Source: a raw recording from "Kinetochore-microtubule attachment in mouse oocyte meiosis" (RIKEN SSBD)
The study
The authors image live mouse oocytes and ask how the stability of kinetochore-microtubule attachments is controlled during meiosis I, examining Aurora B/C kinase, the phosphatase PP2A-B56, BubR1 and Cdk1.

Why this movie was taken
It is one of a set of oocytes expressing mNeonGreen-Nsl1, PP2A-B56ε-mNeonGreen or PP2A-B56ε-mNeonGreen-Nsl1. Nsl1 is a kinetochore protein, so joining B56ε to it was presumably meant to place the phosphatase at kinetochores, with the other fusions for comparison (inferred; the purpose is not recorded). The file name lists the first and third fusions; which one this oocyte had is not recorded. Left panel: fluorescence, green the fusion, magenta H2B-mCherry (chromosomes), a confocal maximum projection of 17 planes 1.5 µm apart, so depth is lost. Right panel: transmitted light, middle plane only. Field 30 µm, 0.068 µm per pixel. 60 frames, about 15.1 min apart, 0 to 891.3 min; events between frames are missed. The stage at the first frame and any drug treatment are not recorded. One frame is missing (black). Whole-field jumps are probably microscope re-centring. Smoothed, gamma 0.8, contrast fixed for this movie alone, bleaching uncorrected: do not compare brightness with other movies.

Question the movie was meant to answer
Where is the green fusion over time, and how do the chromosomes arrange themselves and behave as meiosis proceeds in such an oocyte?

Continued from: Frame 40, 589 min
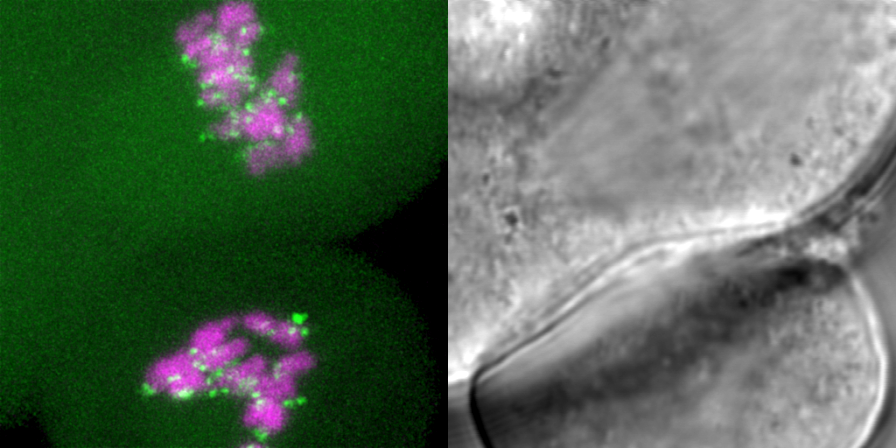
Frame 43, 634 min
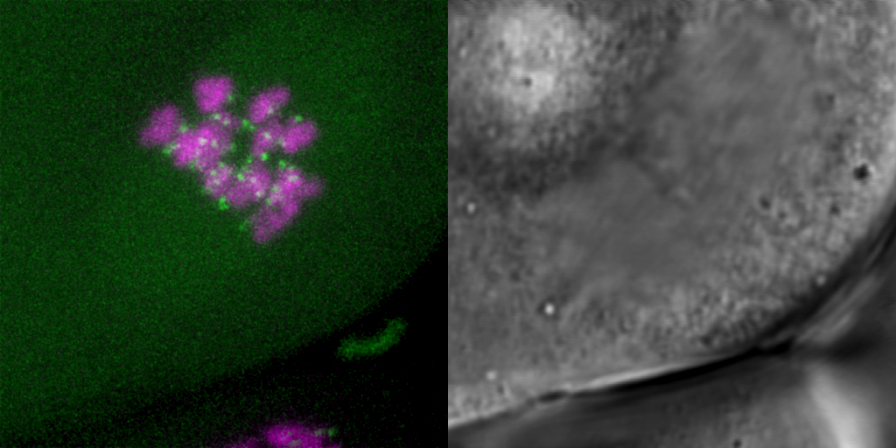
The oocyte's chromosomes are probably in prometaphase of meiosis II, organised around a central microtubule array rather than aligned on a plate. The column broadened by 604 min, and more arms splayed outward by 619 min. Now a group about 12 µm across surrounds a small clear centre, with many fusion foci inside or facing inward and H2B-labelled arms outside. This resembles the meiosis I belt, with kinetochores drawn inward and arms pushed out, although microtubules are unlabelled and rotation may contribute. My 589 min suggestion that sister kinetochores were beginning to face opposite poles was premature.

The polar body's chromosomes kept nearly the same open arrangement through 619 min, then moved mostly out of view. Its cytoplasmic signal has fallen relative to the oocyte's, and its foci had also dimmed by 619 min. Loss of fusion protein from a separate cytoplasm could explain this, though movement in depth could too.

A curved fusion-positive body without H2B, nearly 5 µm long, appeared in the gap by 619 min. It may be a cytoplasmic fragment or midbody remnant.

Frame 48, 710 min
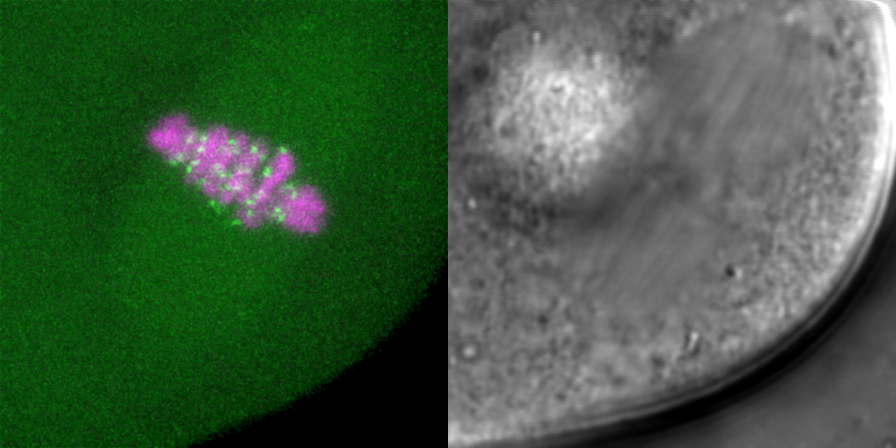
The oocyte's chromosomes have congressed into a metaphase II-like plate, probably as sister kinetochores came under opposing pulls on a bipolar spindle. The clear centre closed by 650 min and the group became a band by 665 min. A cluster at one end lagged until 695 min, then drew in. The plate is now about 13 µm long but only about 5 µm thick, with several chromosomes lying parallel across it and fusion foci along both flanks. End chromosomes still point their arms outward, probably beyond the spindle's edge.

Fine parallel streaks cross a granule-poor zone roughly 25 by 11 µm, perpendicular to the plate. They extend well beyond the chromosomes on both sides, so here they are more likely spindle fibres. The axis lies roughly parallel to the nearest cortex, as in other metaphase II oocytes.

The set is far thinner along its axis than the bivalents were before anaphase I. Dyads are shorter than stretched bivalents, so the contrast does not show that whatever kept the bivalents spread has gone. The fusion stays at kinetochores, and its diffuse pool is about a quarter brighter over the spindle zone than in the surrounding cytoplasm, perhaps because organelles are excluded there or because it binds the spindle. Its identity is still unknown. The polar body has left the field.

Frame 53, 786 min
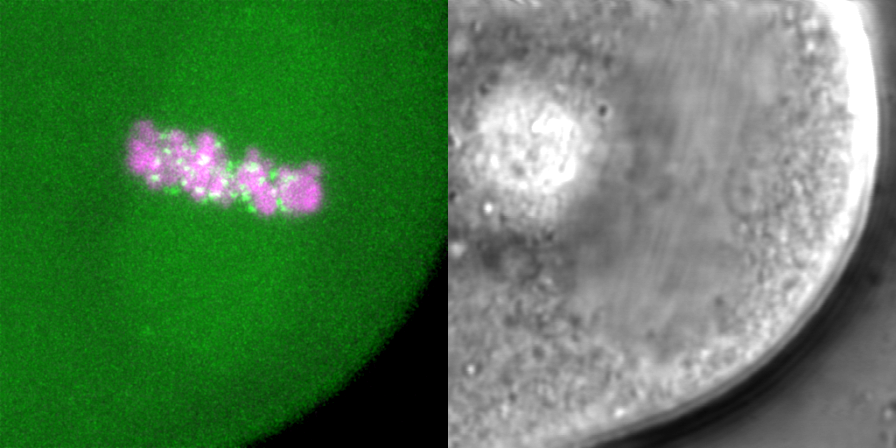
The oocyte is holding a bipolar metaphase II-like spindle without starting anaphase II, while its chromosomes keep adjusting position on it. The plate lost its straight edge between 725 and 770 min: one chromosome at its end away from the cortex sat about 3 µm toward one pole, and the plate bent at varying places. By 786 min that chromosome was back in line and the plate was straight, about 13 µm long and 4.5 µm thick. Unequal or changing kinetochore pulls could cause such excursions, though a disc tilting in depth could mimic some bending.

The plate turned about 15-20° and the streaks across it turned similarly, as expected if the spindle rotated as a unit or with the oocyte. Its axis remains roughly parallel to the nearest cortex.

The fusion persists at kinetochores along both flanks. Nearly 5 h after anaphase I was first seen, unseparated sisters fit the usual Emi2-maintained metaphase II arrest, not tested here.

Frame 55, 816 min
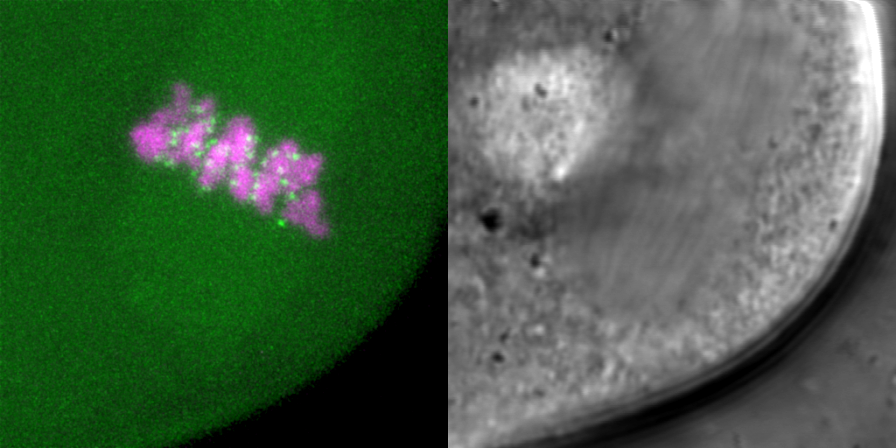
The oocyte still holds its metaphase II-like spindle without separating sisters, but the chromosomes have loosened sideways on the plate. By 801 min both ends of the compact band had flared into forks. By 816 min individual chromosomes stand side by side across it, so the plate spans about 14-15 µm and is slightly thicker than before. Most fusion foci remain near the middle while H2B-labelled lobes reach toward both poles and outward at the ends. This is the arrangement expected of dyads joined only at their centromeres: separase removed arm cohesin at anaphase I, so sister arms can splay while pericentromeric cohesin holds. A disc tilting in depth could also expose more of each chromosome.

Plate and streaks turned together by about 10-13°, back in the opposite direction to the turn before 786 min, so the spindle or the whole oocyte is rocking rather than rotating steadily; the axis is still roughly parallel to the nearest cortex.

A bright fusion focus at one end lies just off H2B, perhaps a kinetochore pulled poleward or an aggregate. No second set of foci moves away, so the arrest holds.

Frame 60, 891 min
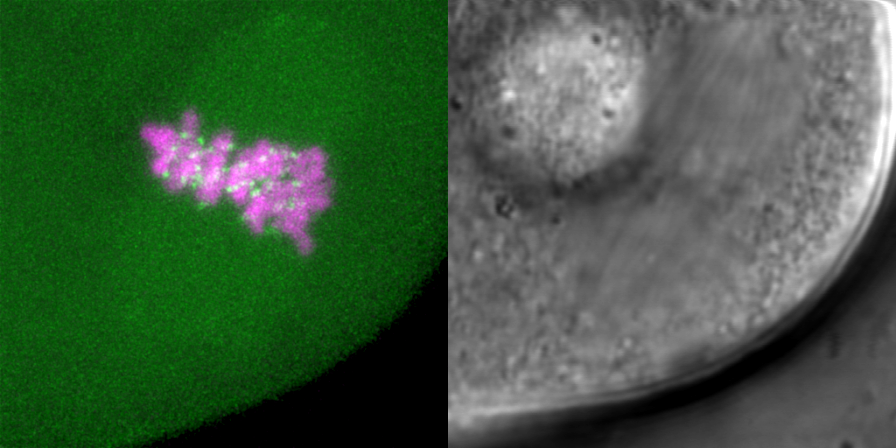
The oocyte still holds its metaphase II-like spindle, with no second division, but the chromosomes keep shifting and now occupy a plate of uneven thickness. The layer thickened to about 7 µm by 861 min, then narrowed in its middle. By 891 min, the end nearest the cortex is a crowded cluster about 6-7 µm across, while the rest is thinner. The plate is therefore less tight than at 786 min, when it was about 4.5 µm thick. Unequal kinetochore pulls could keep dyads moving, although tilt or rolling could also expose chromosomes hidden in depth.

Faint streaks still cross the granule-poor zone on both sides, consistent with a persistent bipolar spindle. The bright off-chromosome focus stayed beside the same end chromosome through 861 min, then became indistinguishable. This favours a displaced kinetochore over a free aggregate, without proving it.

The fusion remains among the chromosomes, mostly as kinetochore foci, as it has through both the first division and this arrest, with a weaker diffuse pool that is still brighter over the spindle zone. No second chromosome set moves away, so sister cohesion probably persists. The fusion's identity, and hence any phosphatase effect, remains unresolved.

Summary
Mouse oocytes resume meiosis by breaking down the germinal vesicle and condensing bivalents. Kinetochores then attach to a spindle built without centrosomes. Here the fusion flooded the still-outlined nucleus at 30 min and breakdown followed by 45 min; bivalents formed an irregular ring by 166 min. By 272 min most were stretched along a common axis, homologues pulled apart but still held by chiasmata. Biorientation outran congression: at 438 min the granule-poor spindle zone was an elongated barrel, yet bivalents still spread about 15 µm along it. Anaphase I began between 453 and 483 min without a tight plate having been seen, roughly 7-7.5 h after breakdown. A large polar body was nearly or fully separated by 559-574 min. Both chromosome sets stayed condensed. The oocyte's set opened into a prometaphase II-like group by 634 min and a metaphase II-like plate by 710 min. That plate rocked about 15° one way and back and repeatedly loosened, but sisters had not separated by 891 min, consistent with metaphase II arrest.

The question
The movie answers the descriptive question partly. The fusion starts in clustered perinucleolar patches (0 min), enters the nucleoplasm just before breakdown (30 min), then marks kinetochores on bivalents (121-453 min), both segregating sets (483-589 min) and the metaphase II-like plate (710-891 min). A diffuse cytoplasmic pool fades during meiosis I, returns after anaphase I, and in meiosis II is about a quarter brighter over the spindle zone. Bivalents biorient but align poorly (272-438 min), homologues segregate (483-514 min), and the oocyte's chromosomes later form a thinner, fluctuating plate (710, 786 min). Equal segregation cannot be judged, because projection overlaps chromosomes and sets left the field. The movie cannot show whether tethered B56 caused poor alignment: the fusion is unidentified, microtubules and attachment stability are unmeasured, and the other oocytes of the set are equally unassigned.

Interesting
1. The oocyte was last seen before anaphase I with bivalents spread about 15-16 µm along the axis (453 min). The checkpoint may have been satisfied by attachment without alignment; in other mouse oocytes it responds weakly to misaligned bivalents [PMC3898714]. Two other oocytes of this set had narrowed to about 9-10 µm just before anaphase, one of them by about 4 µm in its last 15 min, so a brief plate in the missing frame is possible here. Mad1 or Mad2 imaging every 1-2 min, with cold-stable microtubule staining, would test this.

2. The first polar body looks unusually large: its seam with the oocyte was about 28 µm long at 559 min. The spindle may have entered anaphase before reaching the cortex, which only touched a corner of the field at 453 min. In other mouse oocytes, migration after anaphase onset also limits polar body size [PMC6168559]. Another oocyte of this set also cut off a very large second cell, so this is not unique. I am moderately confident about size, less about cause. Whole-oocyte imaging of spindle position and polar body volume in both fusions would test it.

3. The cytoplasmic fusion signal fell to the display floor during meiosis I (272-378 min), then rose around and after anaphase I (483-574 min) and stayed high to 891 min. A few single frames, 589 and 786 min among them, are brighter throughout, transmitted light included, and should not be read as biology. Two other oocytes show the same fall and return. Bleaching cannot explain the rise; renewed synthesis or reduced degradation after anaphase could, or shallower imaging. I am confident of the trend, unsure of its cause. An inert co-expressed fluorophore, plus translation or proteasome inhibitors, would separate these.

